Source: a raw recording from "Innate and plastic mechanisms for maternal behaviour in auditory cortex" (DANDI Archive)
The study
The authors imaged calcium in excitatory or inhibitory neurons of the auditory cortex of female mice while playing pure tones, recorded pup distress calls, or calls morphed to be faster or slower. They ask how much of the cortex's sensitivity to pup calls is innate, and how experience with pups and oxytocin shape it.

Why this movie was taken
It is one of many recordings made to compare neural responses across call tempos and between naive and pup-experienced animals; it was not picked for its content. Mouse EV44 (C57BL/6 in the metadata) is a virgin female co-housed with a mother and litter. One grey panel shows two-photon imaging of a calcium indicator (type not recorded) in inhibitory neurons of the left auditory cortex in vivo; a cell brightens as calcium rises with firing. Pup calls with changed intervals between syllables were played, but sound times are not stored. The clip is an excerpt (raw frames 594-827 of 1220), 230 frames over 58.62 s, about 0.26 s apart. A 5-frame (1.3 s) running mean and spatial smoothing blur fast events; fine flickering grain is photon noise. Motion and bleaching are uncorrected, contrast is fixed, scale is not recorded, and the view may be rotated or mirrored.

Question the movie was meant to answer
Do inhibitory neurons change brightness while tempo-morphed pup calls are played, and if so which cells, when and for how long?

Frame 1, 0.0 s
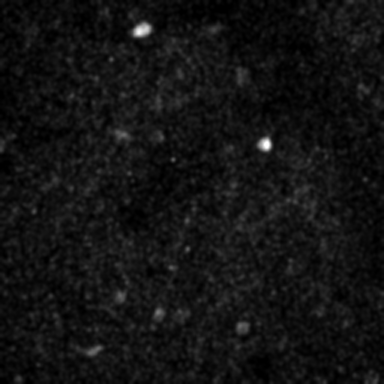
The tissue is auditory cortex in a living virgin female mouse housed with a mother and litter, and the indicator is confined to inhibitory neurons. In cortex generally, these GABA-releasing cells are a minority of about one in five or six. They are driven by thalamic and local excitatory input, and they set the gain, timing and tuning of their excitatory neighbours. When an interneuron fires, calcium enters through voltage-gated channels and the indicator brightens, then decays more slowly than the spikes themselves. The experiment asks whether these cells follow pup calls whose syllable spacing has been changed, since call rhythm is a cue that experience with pups may retune.

At this moment the network looks mostly quiet. Two well-separated somata are bright, while roughly ten others are barely above the surrounding neuropil, including a compact round cell and an elongated one that seems to taper into a process. Tiny puncta between the somata are probably dendrites or axons crossing the focal plane. The two bright cells may be firing, but one frame cannot separate this from heavy indicator expression, high resting calcium or poor cell health. Only a rise and fall would show activity, and without sound times it could not be tied to a particular call.

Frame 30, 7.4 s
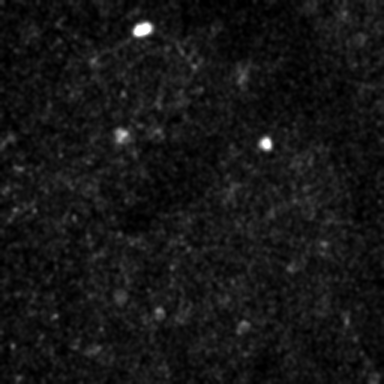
At least one interneuron now shows repeated rises and falls of indicator signal, probably from firing, which resolves part of the earlier doubt about the two bright cells. The brightest soma dims by 1.0 s, doubles to a peak at 3.1–3.6 s, falls to its lowest near 5.1 s, then climbs again through 7.4 s. Thin processes running out from it come and go on the same schedule. They are probably its dendrites, filling with calcium as spikes spread back from the soma or as synaptic input arrives.

A dimmer neighbour and a faint elongated body near the processes rise and fall with roughly the same timing, and the second bright cell dips at 2.0 and 5.1 s and recovers after each. Shared excitatory drive, perhaps from a call, could coordinate them; arousal or spontaneous network activity could too. Nothing slides sideways, and when the group brightens after 5 s almost no structure dims in exchange, which argues against refocusing. The compact round cell keeps its own course, brightest at 3.6–4.1 s, so the whole field is not simply scaling. However, the tapering cell fades after 1.5 s, so slight focal drift may contribute.

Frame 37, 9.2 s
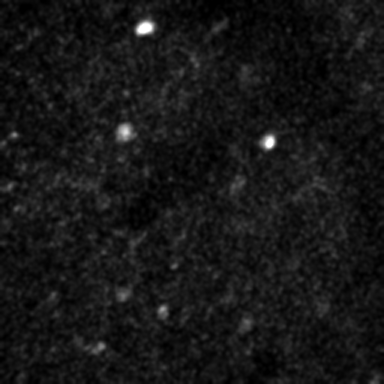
The brain itself appears to move over this interval, and no interneuron shows a clear new calcium transient. From about 8.2 s every soma slides the same way together, while the set of visible structures changes: the branches beside the brightest soma fade although that soma stays bright, a different short process appears nearby, several faint bodies disappear, and others sharpen. That combination fits tissue shifting in depth as well as sideways, probably from a posture change or another body movement. The dimmer neighbour becomes rounder and fuller as the shift proceeds, so its apparent brightening may be a new optical section through its soma.

My earlier reading of firing, with processes filling on the soma's schedule, survives this. Those rises came while the tissue held its sideways position, and they lit soma and processes together rather than swapping one set of structures for another. A depth change without sliding cannot be fully excluded.

The two brightest interneurons remain bright throughout, consistent with continued firing or with high resting calcium or strong expression. If the animal moved, arousal could also alter interneuron firing, which these frames cannot separate from motion.

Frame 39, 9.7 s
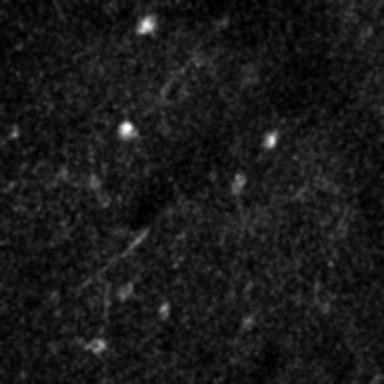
The cortex is still shifting under the focal plane, and the imaged slice now cuts through different parts of the interneurons. All somata slide together in the same direction, while a long, straight neurite comes into view within half a second beside a dark gap in the neuropil, probably a blood vessel. A dendrite cannot grow that fast, and calcium filling it would not explain why an elongated soma not seen at the start also comes into view, or why another soma, near a second faint process and probably the tapering cell of the first frame, takes on a ring shape. That ring probably marks cytoplasm around a nucleus that excludes the indicator, so the plane now crosses mid-soma.

The two brightest interneurons dim together while their dimmer neighbour brightens further. Falling calcium in the pair and firing in the neighbour are possible, but moving out of and into focus explains both more simply. The running average probably makes a quicker jump look gradual. No call response can be assigned here.

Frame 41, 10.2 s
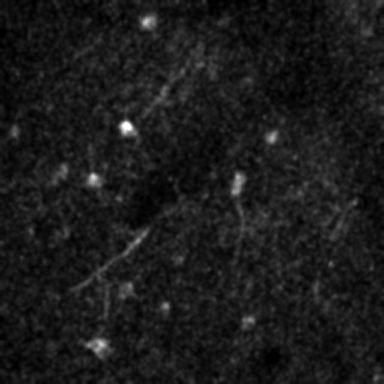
The cortex is still moving through the focal plane, and the slice now runs along several interneuron dendrites. The newly visible elongated soma sharpens, and a thin dendrite becomes continuous with one end of it. It is not the tapering cell of the first frame, which lies elsewhere and is probably the ring-shaped one. A second straight neurite emerges near the brightest soma, aimed at it but stopping short, so whether it belongs to that cell is uncertain. The ring-shaped soma fills out, as expected if the plane leaves its nucleus for cytoplasm.

The two formerly brightest interneurons keep dimming and a small compact soma shrinks, while their neighbour, now the brightest, holds its signal. Such opposite changes again suggest depth more than shared calcium change.

The best candidate for real activity is a faint soma beside the dark gap, which brightens steadily over the half second. However, it also becomes rounder as a process below it fades, so refocusing is at least as likely. If its calcium did rise, it should decay while its outline stays sharp.

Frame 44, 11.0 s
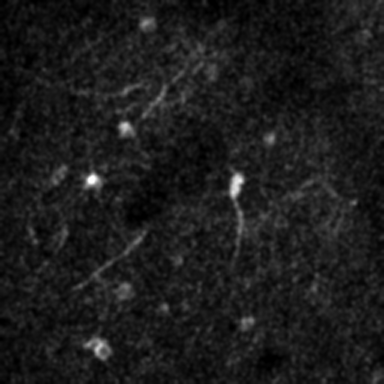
The cortex keeps moving through the focal plane, now mostly in depth, as the somata hardly slide sideways while the plane picks up different parts of the interneurons. Two curved neurites emerge, one near the formerly brightest soma and one arching beyond the elongated cell, while the long neurite by the dark gap and its side branch fade. The ring-shaped cell shows its dark nucleus again, so the plane has re-entered mid-soma; an indicator kept out of the nucleus also suggests a healthy cell.

The soma beside the gap brightens further, with short stubs at its edge, and the elongated cell brightens together with its dendrite. Firing could do both, since back-propagating spikes raise dendritic calcium, but better focus predicts the same. The soma that was brightest dims over about half a second while keeping its outline. That could be calcium decay, but a compact soma and the topmost one fade too, so depth change remains the simpler explanation.

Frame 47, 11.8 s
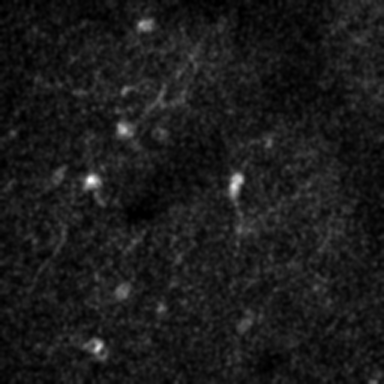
The cortex is still drifting through the focal plane, which now leaves several dendrites it had been following, and no interneuron shows a convincing calcium transient. The elongated cell keeps a bright soma while its dendrite thins and breaks up, mostly between 11.5 and 11.8 s. Thin dendrites can clear calcium faster than somata because of their high surface-to-volume ratio, so decay after firing would look similar. However, the long straight neurite below the dark gap fades over the same period and is reduced to a fragment, while a faint ring-shaped soma, probably cut through its nucleus, emerges at the gap's upper edge. Tilt or depth change explains these losses and gains together.

The brightest soma gives the same answer: its core dims slightly as a short curved process appears beneath it. Back-propagating spikes would more likely brighten both. Its persistent brightness shows neither a clear rise nor the sharp-outlined decay expected of a transient.

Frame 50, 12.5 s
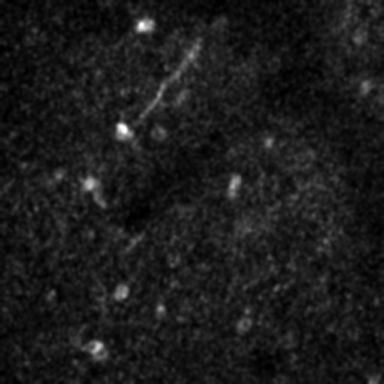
The cortex is still moving through the focal plane, and the slice now follows one long interneuron neurite almost unbroken. That neurite joins up from faint pieces, mostly by 12.0–12.3 s, and points at the soma on the edge of the dark gap, which brightens most between 12.0 and 12.3 s and then holds. A small break remains between them, so it is probably that cell's dendrite, but this is not proven.

Soma and neurite brightening together is what spikes spreading back into a dendrite could produce, making this cell a candidate for real firing. Yet the neurite's side branch fades as its main shaft strengthens, and a calcium rise alone should not assemble one branch while erasing its neighbour. The previously brightest soma and the elongated cell dim, the latter losing its dendrite, while the topmost soma brightens and a lower one shows a dark nucleus. Refocusing explains this mixture best, though firing may add to it.

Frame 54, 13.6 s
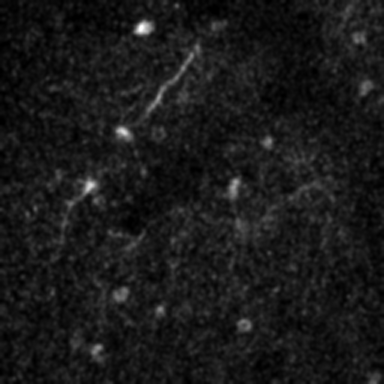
The cortex keeps shifting in depth, and the slice now follows a different dendrite of the interneuron beyond the soma at the dark gap's edge. From 13.1 s a thin process emerges on this cell's other side, and by 13.6 s it runs continuously out of the soma and bends away, while the stub seen at 12.5 s shrinks to a small round remnant. The stub may be a second dendrite or part of another cell. A calcium rise could light up a dendrite, but it would not remove the neighbouring stub or make the soma more angular, so refocusing fits better.

The candidate for firing from the last note now looks weaker: its soma dims and flattens, mostly by 13.6 s, while the long neurite aimed at it stays bright and sharpens. After shared firing, the thin dendrite would usually clear calcium first.

Elsewhere a lower soma becomes a crisp ring around its nucleus, another shrinks, and a faint arching neurite appears. No transient is convincing.

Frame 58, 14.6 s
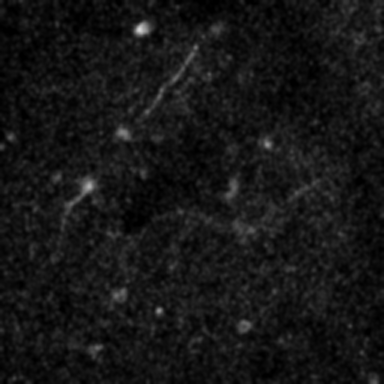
The cortex is still moving in depth, and the slice now leaves the interneuron at the dark gap's edge together with the long neurite aimed at it. This soma dims steadily through the interval, and the neurite stays bright until about 14.1 s, then thins and fades. Calcium pumped out after firing could produce such a decline, with the neurite lagging. However, the adjacent ring-shaped cell collapses to a faint smear, two somata at the far side of the field nearly disappear, and two small bodies emerge at the opposite edge, which argues for a changing, perhaps tilted, section.

The interneuron with the bent dendrite becomes rounder and slightly dimmer, while its proximal dendrite stays clear and the distal part weakens. That dendrite has now stayed attached to the soma for about a second, supporting its identity. The lower ring-shaped soma partly fills in, probably as the plane leaves its nucleus, and the elongated cell dims. No cell shows a convincing calcium rise.

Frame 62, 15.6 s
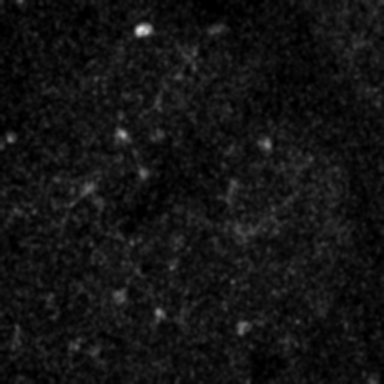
The plane through the cortex is still changing depth, and the interneuron at the dark gap's edge separates from the long neurite aimed at it. The neurite weakens from 14.8 s and by 15.4 s is only fragments, while the soma becomes compact and brighter, mostly from 15.4 s. The last note's idea that the slice was leaving both together was too simple. A new burst of firing could brighten the soma, but it would not break up a dendrite of the same cell, so refocusing fits better.

From 15.1 s a faint thin process runs from this soma toward a small body that brightens at the gap's border. It may be another dendrite, with the body a small soma or a thickened stretch of process.

The interneuron with the bent dendrite dims along with it, mostly after 14.8 s. Calcium clearance could contribute, but the arching neurite and elongated cell fade too. The topmost soma stays bright, and no call response is convincing.

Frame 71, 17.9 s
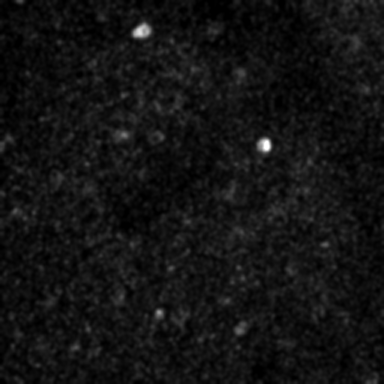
One interneuron across the dark gap from the gap-edge cell becomes the brightest in the field, the largest single-cell rise in recent frames. Its soma strengthens from about 16.4 s, has roughly tripled by 17.9 s and is still brightening. That is longer than the 1.3 s average would spread an abrupt jump, so the underlying change is probably gradual. Sustained firing could build up calcium like this, but the soma also changes from angular to round, as it would if the plane moved toward its middle.

The cortex is probably still settling in depth early in this interval. The gap-edge soma flattens and dims, the thin process and small body below it disappear, and its faint neighbour opens into a ring around a dark nucleus. The topmost soma brightens to a peak at 16.4 s, as does the gap-edge soma, and dips by 17.4 s, so those two may also share a brief rise of calcium. Refocusing explains many of these changes together, though firing may add to the bright cell's rise. A later decay with its round outline and neighbours unchanged would support a true transient.

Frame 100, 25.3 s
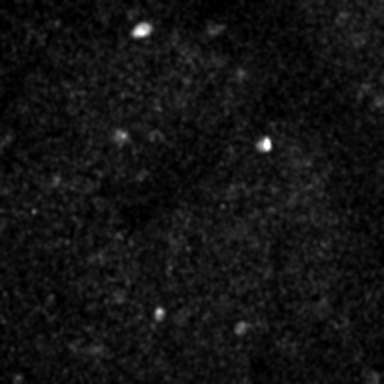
The bright interneuron across the dark gap reaches a peak and then loses much of its signal, the best single-cell candidate so far for prolonged firing. It is strongest around 21–22 s, falls to a little over half by 24.6 s and is recovering by 25.3 s, without sliding sideways. The rounded lower soma and other faint somata below the gap keep roughly their signal meanwhile, so this largely passes the last note's test and suits sustained spiking followed by calcium clearance. The soma becomes lopsided as it dims, so a small depth change is not excluded, though display saturation may have hidden that shape at the peak.

A second group follows a different course. The topmost and gap-edge somata, a faint elongated body and neurites below the topmost cell all strengthen together, peak at about 23.6–24.6 s and begin to fade by 25.3 s. The gap-edge soma doubles and the elongated body triples. The small lower soma climbs separately from 20.5 s, to about three times its signal by 25.3 s. When the tissue moved near 10 s, whole sets of structures were swapped; here the across-gap cell is almost the only thing that dims as the others brighten. Shared excitatory drive or arousal is therefore a better explanation for the group than refocusing.

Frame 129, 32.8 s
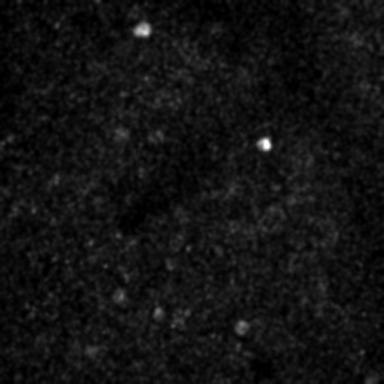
Several interneurons lose signal within about the same 2 s, the best candidates so far for calcium being cleared after shared firing. The topmost soma and the small lower soma are still bright at 26.6 s; the topmost halves by 28.2 s, and the small one is down to about a quarter by 29.2 s. The gap-edge soma and the faint elongated body also fade by about 28 s. Nothing slides sideways, other faint somata keep their signal, and the rounded soma near the small one rises slightly instead, so the whole field is not dimming. Less shared excitatory drive or a fall in arousal could have quieted the group. A small depth change remains possible, since the topmost also becomes lumpier, though less saturation could expose that texture.

The topmost soma rises again briefly near 32 s, and the small lower one recovers weakly with it. The interneuron across the dark gap follows its own course: it recovers to a second peak by 26.6 s, stays bright until about 32 s and has begun to dim at 32.8 s. Its long signal fits sustained firing, high resting calcium or strong expression. The scattered puncta flicker without a consistent course, and no call can be assigned.

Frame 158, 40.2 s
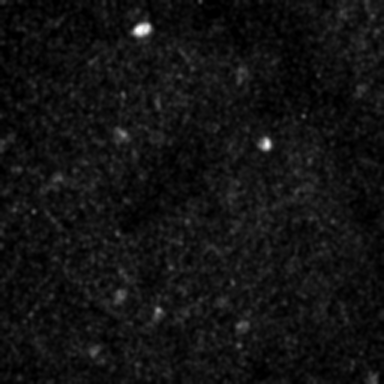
The topmost interneuron brightens twice in this interval, probably through renewed firing, while the one across the dark gap follows a largely separate course. The topmost soma doubles briefly to a peak at 35.3 s, falls back by 37.9 s, then is more than twice as bright again by 39.9 s. The gap-edge soma strengthens slightly both times. At the second rise faint neurites below the topmost soma and the elongated body also return, and the small lower soma brightens a little. The same structures joined the topmost soma at 22.8–24.1 s, which fits a recurring group of interneurons with their dendrites filling. A plane returning to one depth could repeat the pattern too, but few other structures change with it.

The interneuron across the gap dips clearly at 33.3–33.8 s and recovers by 34.8 s, stays bright until about 37.4 s, and is weaker by 38.4–40.2 s. No soma is displaced more than slightly, so the dip and recovery may be real calcium changes. The tapering cell low in the field strengthens modestly from about 37 s, so slow focal drift could add to the final decline.

The remaining faint somata and neuropil show only small flickers, so there is no sign of broad interneuron recruitment, and no call response can be assigned.

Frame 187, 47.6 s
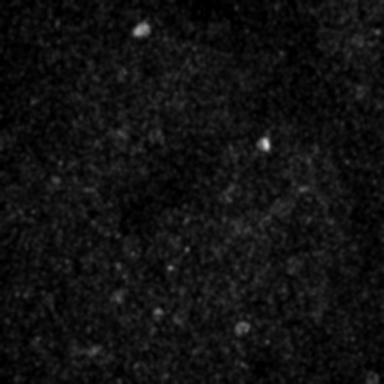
The topmost interneuron and its companions rise and fall together again, and the interneuron across the dark gap partly joins them rather than alternating with them. The topmost soma is low at 41.5 s, peaks at 43.0 s, dips slightly at 44.0 s, peaks again at 45.6 s and is below half by 47.1 s. The gap-edge soma doubles by 42.5–43.0 s, the elongated body and small lower soma strengthen over the same seconds and fade by 46.6 s, and the neurites below the topmost cell are clearest when it is bright. Since few structures dim as these brighten, shared calcium changes fit better than the cortex moving back and forth. The rounded soma does show a clearer ring around its nucleus by 47.6 s, so a small depth change may add to the final fading.

The interneuron across the gap is low at 41.0 and 44.0 s and stronger at 42.0–42.5 and 45.6 s. Its second recovery more than doubles its signal while neighbouring somata barely change, which suits firing in that one cell. A diffuse glow in the neuropil on its side of the field fades at the same time, so something other than this cell's calcium also changed. No call response can be assigned.

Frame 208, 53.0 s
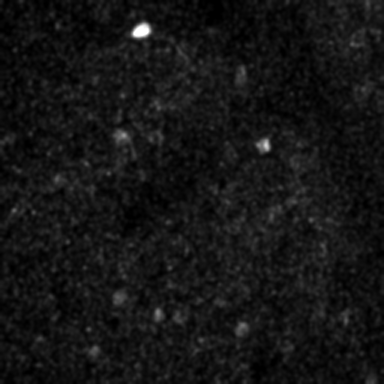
The topmost interneuron brightens strongly again, most likely in another rise of calcium shared with its companions. Its soma begins to climb at about 49.5 s, has more than doubled by 51.2 s, eases slightly at 52.5 s and is near display saturation at 53.0 s. The elongated body grows severalfold by 51.2–51.7 s, the gap-edge soma strengthens by 50.2 s, and neurites below the topmost cell return. By 53.0 s the gap-edge soma also shows a thin attached process, probably its dendrite. Calcium spreading into dendrites would light somata and processes together like this, and little else disappears as they appear. A return to the depth seen near 40 s remains possible, because the lower ring-shaped soma partly fills in over its nucleus.

The small lower soma keeps different time. It doubles by 50.2 s and is back to its starting level by 51.2 s, just when the topmost is strong. Two other lower cells, including the tapering one, brighten with it around 49–50 s. These lower cells could share a separate drive, or a slight tilt could bring them into focus together. The interneuron across the gap is dim by 48.6 s, rises a little near 50.7 s, is dim again at 52.5 s and is recovering at 53.0 s. No call response can be assigned.

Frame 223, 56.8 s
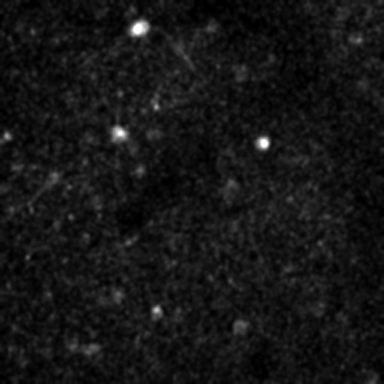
Two different events pass through these interneurons. In the first, at 53.2–54.5 s, the topmost soma saturates while its neurites, the gap-edge soma, the elongated body, the interneuron across the gap and the small lower soma all strengthen, and by 55.5 s most have faded. The tissue hardly slides during this, and little dims in exchange, so it is a good candidate for coordinated firing under shared excitatory drive or arousal. The topmost soma stays saturated until about 55.5 s although its neurites have nearly vanished; thin dendrites can clear calcium faster than a soma, and saturation may hide some of its decline.

The cortex then moves again. From about 55.8 s all somata slide slightly the same way, and the gap-edge soma, weak at 55.5–56.1 s, becomes strong by 56.8 s. The interneuron across the gap turns from angular to round and bright first, and the small lower soma strengthens last. The gap-edge cell has lost its process, the elongated body fades, and a neurite and several small bodies appear elsewhere. A new optical section explains much of this second change, though movement-related arousal could add real calcium. No call response can be assigned.

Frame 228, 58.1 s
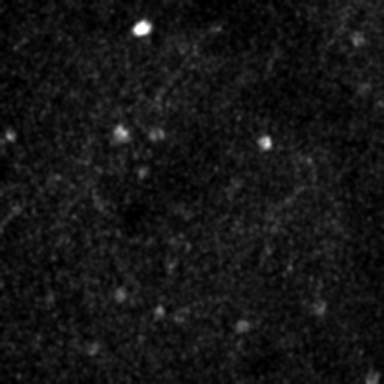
The cortex keeps moving through the focal plane, and the three interneurons that brightened together by 56.8 s now dim, one earlier than the other two. The cell across the gap falls first, reaching its lowest at about 57.6 s, and becomes angular again. The gap-edge soma and the small lower soma peak together at 57.3 s, then lose roughly 40–50% of their signal by 58.1 s, the gap-edge soma turning lumpy. Calcium clearance after firing could take about this long, but the faint cell beside the gap-edge soma meanwhile brightens and opens into a ring around its dark nucleus. A curved neurite assembles beyond the cell across the gap as the body below that cell and the neurite near the topmost soma fade, and all somata slide slightly back together.

The two that fall together still suit shared firing, but with the section changing around them they are a weak candidate. The topmost interneuron stays saturated, so sustained firing, high resting calcium and strong expression cannot be separated here. With motion this strong and no sound times, these frames neither show nor exclude a call response.

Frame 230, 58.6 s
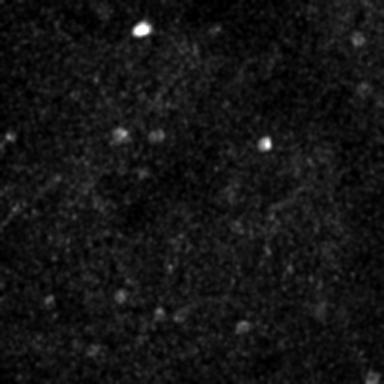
The cortex is still moving through the focal plane as the clip ends, and no interneuron shows a convincing new calcium transient. The gap-edge soma keeps dimming and the faint body below it nearly vanishes. Calcium clearance could contribute, but over the same half second a small soma emerges in the lower part of the field while one on the opposite side spreads into a smear. The arched part of the curved neurite also fades while its straighter shaft persists, and all somata slide slightly the same way. A changing, probably tilted, section explains gains and losses together.

The interneuron across the gap becomes rounder again and brightens a little, so its fall to 57.6 s did not continue as a simple decay. The topmost cell remains saturated, which could hide changes in its firing.

Across the clip, motion confounds the changes at 8–16 s and after about 55.5 s. In the quieter stretches the topmost cell, its dendrites and its companions repeatedly brightened together without other structures being swapped out, so shared firing is the better explanation there. Motion correction, a depth reference and sound times would test it.

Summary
Inhibitory neurons of auditory cortex restrain and time their excitatory neighbours. Firing raises their calcium, so the indicator brightens, but moving tissue also changes which part of a cell is sampled. From 0 to about 7 s two somata dominate a mostly dim population, and the topmost rises and falls twice with its processes and neighbours. From about 8.2 s the brain shifts, by about half a soma width at 10–10.5 s, and also in depth. At 11.0 s the slice contains neurites and two bright interneurons absent at the start, one elongated with a long dendrite, while the two starting cells are dim.

By 15.6 s the somata are back near their starting positions, and depth settles soon after. The soma across the gap then strengthens to about 21–22 s; because it was already bright at 0.0 s, this is partly a return into focus. From about 17.5 to 55.5 s the tissue is laterally steady, and a group of cells repeatedly brightens for a few seconds at a time. Movement resumes around 56 s.

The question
The movie answers this largely for brightness, and not at all for call responses. In the steady stretch the topmost soma, its neurites, the gap-edge soma and a faint elongated body rise and fall together (correlation with the topmost: 0.86 for the gap-edge soma, 0.77 for the body), each episode lasting about 2–4 s, for example at 23.6–24.6, 35, 40, 43, 51 and 53–54.5 s. The small lower soma joins some episodes and ramps alone from 20.5 to 26.6 s. The cell across the gap fluctuates mostly separately, dipping at 24.6, 33.5, 41 and 44 s. The rounded and ring-shaped somata barely follow. Almost nothing dims as the group brightens, unlike the swap of structures at 8–16 s, so calcium is the better explanation, with small depth changes possible. Saturation clips the topmost and across-gap peaks. Changes at 8–16 s and after about 55.5 s cannot be separated from motion. Without sound times, no change can be assigned to a call or its tempo.

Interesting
1. The topmost cell and its companions act as a recurring group. Two other recordings of the same field in this mouse, during ordinary and tempo-morphed calls, show the topmost and gap-edge somata brightening together too (correlations 0.6 and 0.84). Common excitatory input, arousal or calls could drive them; the pairing is fairly certain, its cause unknown. Sound times, pupil size and silent trials would test it.

2. The brain moves and largely returns between about 8 and 16 s. In other mice, brief whisking bouts, spontaneous or sound-triggered, come with whole-body twitches and pupil dilation (PMC13326863), so a movement here could carry arousal and might even be provoked by calls. Motion is highly likely; its cause is a guess. Body video would test it.

3. The topmost soma is often the brightest, yet in steady tissue its signal varies at least threefold. That makes constant high calcium from poor health unlikely, though strong expression may add to it. Cell bodies usually change relatively little with depth shifts of a few microns (PMC7318612), so such swings probably reflect firing. A calcium-independent marker and a depth stack would test this, and later staining could identify its subtype.

